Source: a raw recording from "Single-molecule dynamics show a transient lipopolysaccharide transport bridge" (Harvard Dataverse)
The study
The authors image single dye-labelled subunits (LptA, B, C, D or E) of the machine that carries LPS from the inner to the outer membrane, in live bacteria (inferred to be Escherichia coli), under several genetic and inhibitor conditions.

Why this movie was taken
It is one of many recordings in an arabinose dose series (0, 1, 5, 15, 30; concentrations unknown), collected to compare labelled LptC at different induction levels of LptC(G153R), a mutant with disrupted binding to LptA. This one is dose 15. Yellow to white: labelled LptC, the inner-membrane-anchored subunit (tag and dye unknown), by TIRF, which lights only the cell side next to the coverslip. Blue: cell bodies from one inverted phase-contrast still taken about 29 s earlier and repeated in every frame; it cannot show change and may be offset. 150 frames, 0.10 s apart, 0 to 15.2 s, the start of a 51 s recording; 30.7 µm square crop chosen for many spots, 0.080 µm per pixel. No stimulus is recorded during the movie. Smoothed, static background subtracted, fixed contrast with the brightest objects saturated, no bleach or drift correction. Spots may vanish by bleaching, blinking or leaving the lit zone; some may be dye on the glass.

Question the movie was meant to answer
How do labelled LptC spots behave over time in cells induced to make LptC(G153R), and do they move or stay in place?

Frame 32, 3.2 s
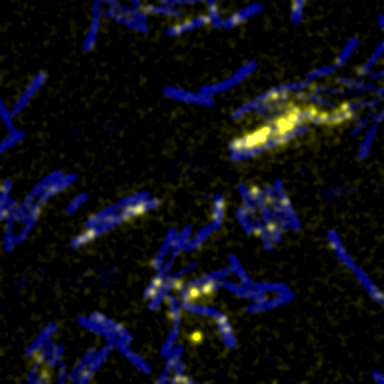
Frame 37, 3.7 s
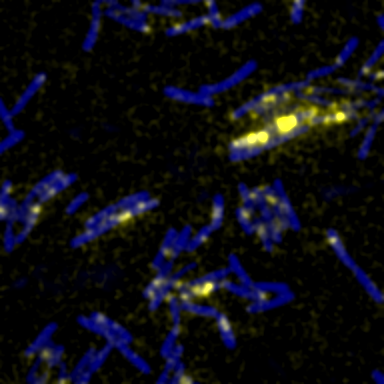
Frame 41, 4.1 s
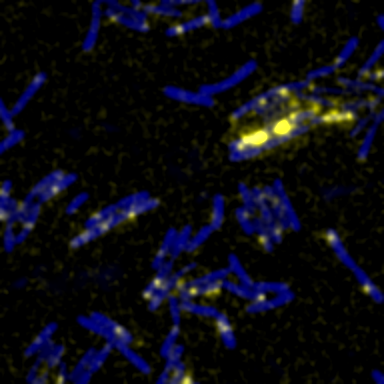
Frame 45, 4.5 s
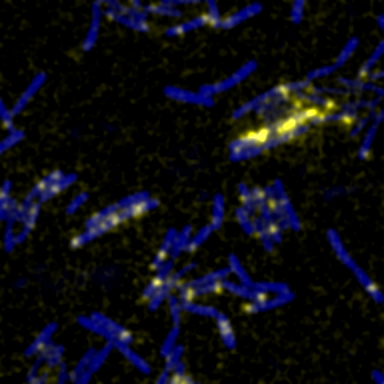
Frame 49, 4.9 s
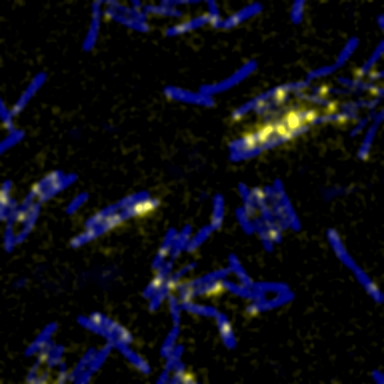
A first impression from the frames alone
LptC returns to the same lower-edge site three times, including the apparent capture. Seen: a focus occupies this lower-edge site around 3.2-3.5 s and 4.3-5.2 s. From 12.4 s to the end, a spot that first travelled about 1.1 µm is held there. By eye, the three occupancies agree to roughly 0.4 µm, although the earlier lower spot crept about 1 µm away by 5.6 s. My notes described a capture but missed that the site had been used before. Inference: this makes the move-then-stop event more interesting, because the site may outlast its occupants, as a tether or membrane trap would. It also weakens the bridge reading, because a cell end confines a mobile inner-membrane protein by shape alone. Late brightening could be a second copy or less motion blur once the spot stops.

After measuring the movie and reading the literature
Repeated LptC visits may be confined wandering
One patch in a raft of bacteria was visited four times by labelled LptC spots in 15 seconds, but the long late stay drifts and probably includes two overlapping spots, and 25 other patches of this movie look alike, so a lasting trap is not needed, though not excluded.

What could not be tested comes first: the full 51 s unsmoothed recording, a membrane outline and labelled LptD are unavailable, so cause is inferred. One simulation also went against my reading, below.

LptC sits in the inner membrane and, unless joined through LptA to the outer membrane, should wander. The reader saw one patch in a raft of cells occupied three times and suggested a lasting trap, noting that cell shape alone might do it.

The repeats are real: four visits, including a dim one missed at frames 62-64, with the three main mean positions within about 0.12 µm. But the first two look like one spot that passes the patch, overshoots by 0.5 µm, returns and climbs away (one missing frame). The patch is about 1 µm from the nearest visible cell tips.

The late 'capture' drifts 0.42 µm over frames 130-141, and its spread is 4.6 times that of a static off-cell dot. Integrated light doubles, the image widens, then light falls back. Only 3.0% of 1961 moving-spot measurements are as bright. This favours about two overlapping spots; smoothing would merge them into one apparently held spot.

Is the patch special? It ranks high in its raft, but another patch scores the same. After removing stationary spots, 25 comparable clusters exist in this movie and 15-41 in each of 4 of 4 others, including the uninduced control. 33 of 213 mobile tracks include a stretch as tight. Some of those could be trapped too, so this shows ordinariness, not cause.

Simulated Brownian motion in cell-sized boxes gives an unbroken 12-frame stay somewhere in 34-89% of runs at D 0.085-0.15 µm²/s, and milder revisit criteria in 58-84% at D 0.08. Against my reading, four visits plus such a stay at one site occur in only 3-22% of runs per cell, and never (0 of 200, six settings) at a site fixed in advance. Because the site was picked by eye from many cells, the any-site rate is the relevant one, but I lower my confidence from 85% to about 70% and raise the trap to about 15%. The reader's refutation condition is only partly met.

Tight stretches are commonest without arabinose (49 of 171 mobile tracks), so the measure responds to immobility, though dose 30 (47 of 209) exceeds dose 15.

The nearest opened paper reports confined motion of TonB in the E. coli inner membrane. The source paper could not be opened. What remains is one co-location, ordinary by count, with its cause untested.

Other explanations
1. Persistent weak trap or tether at the patch, about 15%. For: co-location within about 0.12 µm; strict simulations only 3-22% per cell. Against: 0.42 µm drift, spread 4.6 times the static dot, comparable sites in 5 of 5 movies. Decisive test (51 s unsmoothed record) could not be run.
2. LptC captured in a transport bridge, about 5%. Against: MSD keeps rising during the stay. Tight stretches are commoner in the uninduced movie (49 of 171 mobile tracks) than at dose 15 (33/213, 30/213, 17/116) or 30 (47/209), so the measure responds, but dose 30 exceeding dose 15 breaks a simple dose trend.
3. Glass-stuck dye, about 2%: spots arrive and leave over about 1 µm.
4. Other or mixed causes, about 8%.
Sub-questions, not exclusive: a pole or hidden septum as the confining shape (about 15%, untested); two overlapping cells looking like one site (about 15%, untested); less blur rather than a second spot for the brightening (about 10%: integrated light doubles and the spot widens; against my reading, 3% of single-track measurements are as bright).

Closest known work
PMC5147803 (opened at search-word passages; nearest): TonB, an E. coli inner-membrane protein, confined within about 0.27 µm radius, with simulations of curved cell geometry. Same: confined motion of an inner-membrane protein at about this scale. Different: GFP-TonB, faster imaging, no count of revisits to a patch. Left as new: only that one LptC patch here had four visits, which other patches match.
PMC13056362 (opened at search-word passages): likelihood test of confinement against Brownian motion, using track length and localisation error; method only, and not run here.
PMC9320997 (abstract only): detecting temporal confinement.
PMC10842706 (source, not openable).

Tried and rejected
Drift: no whole-movie shift between first and last 50 frames (0, 0 px), and the off-cell dot moves about 0.01 px between halves of frames 1-36. My first report used dot statistics that included weak fits up to frame 118; corrected here. Repeated frames: none (differences 5.4-9.2). Bleaching: mean signal falls from 12.0 to 8.5, opposite to the late rise. Saturation: up to 30 clipped pixels at 131-141. Registration offset: about 3-4 px in the raft. First dot script failed at the image edge, redone.
Processing risks: smoothing and 2x enlargement merge spots closer than about the fitted width (sigma 3 px, 0.24 µm), so two spots averaged into one centroid can look tighter and brighter; TIRF flattens a curved cell into a projection; the 15 s excerpt and spot-rich crop select busy cells. These could produce part of the apparent single held spot, but not the arrivals.
Not run: the 51 s unsmoothed record, membrane outline, LptD colour, a confinement likelihood test. Simulations are flat boxes with assumed sizes; D 0.08-0.085 under-matches the lag-1 MSD (0.022-0.028 against 0.039 µm²) while D 0.12-0.15 matches it.

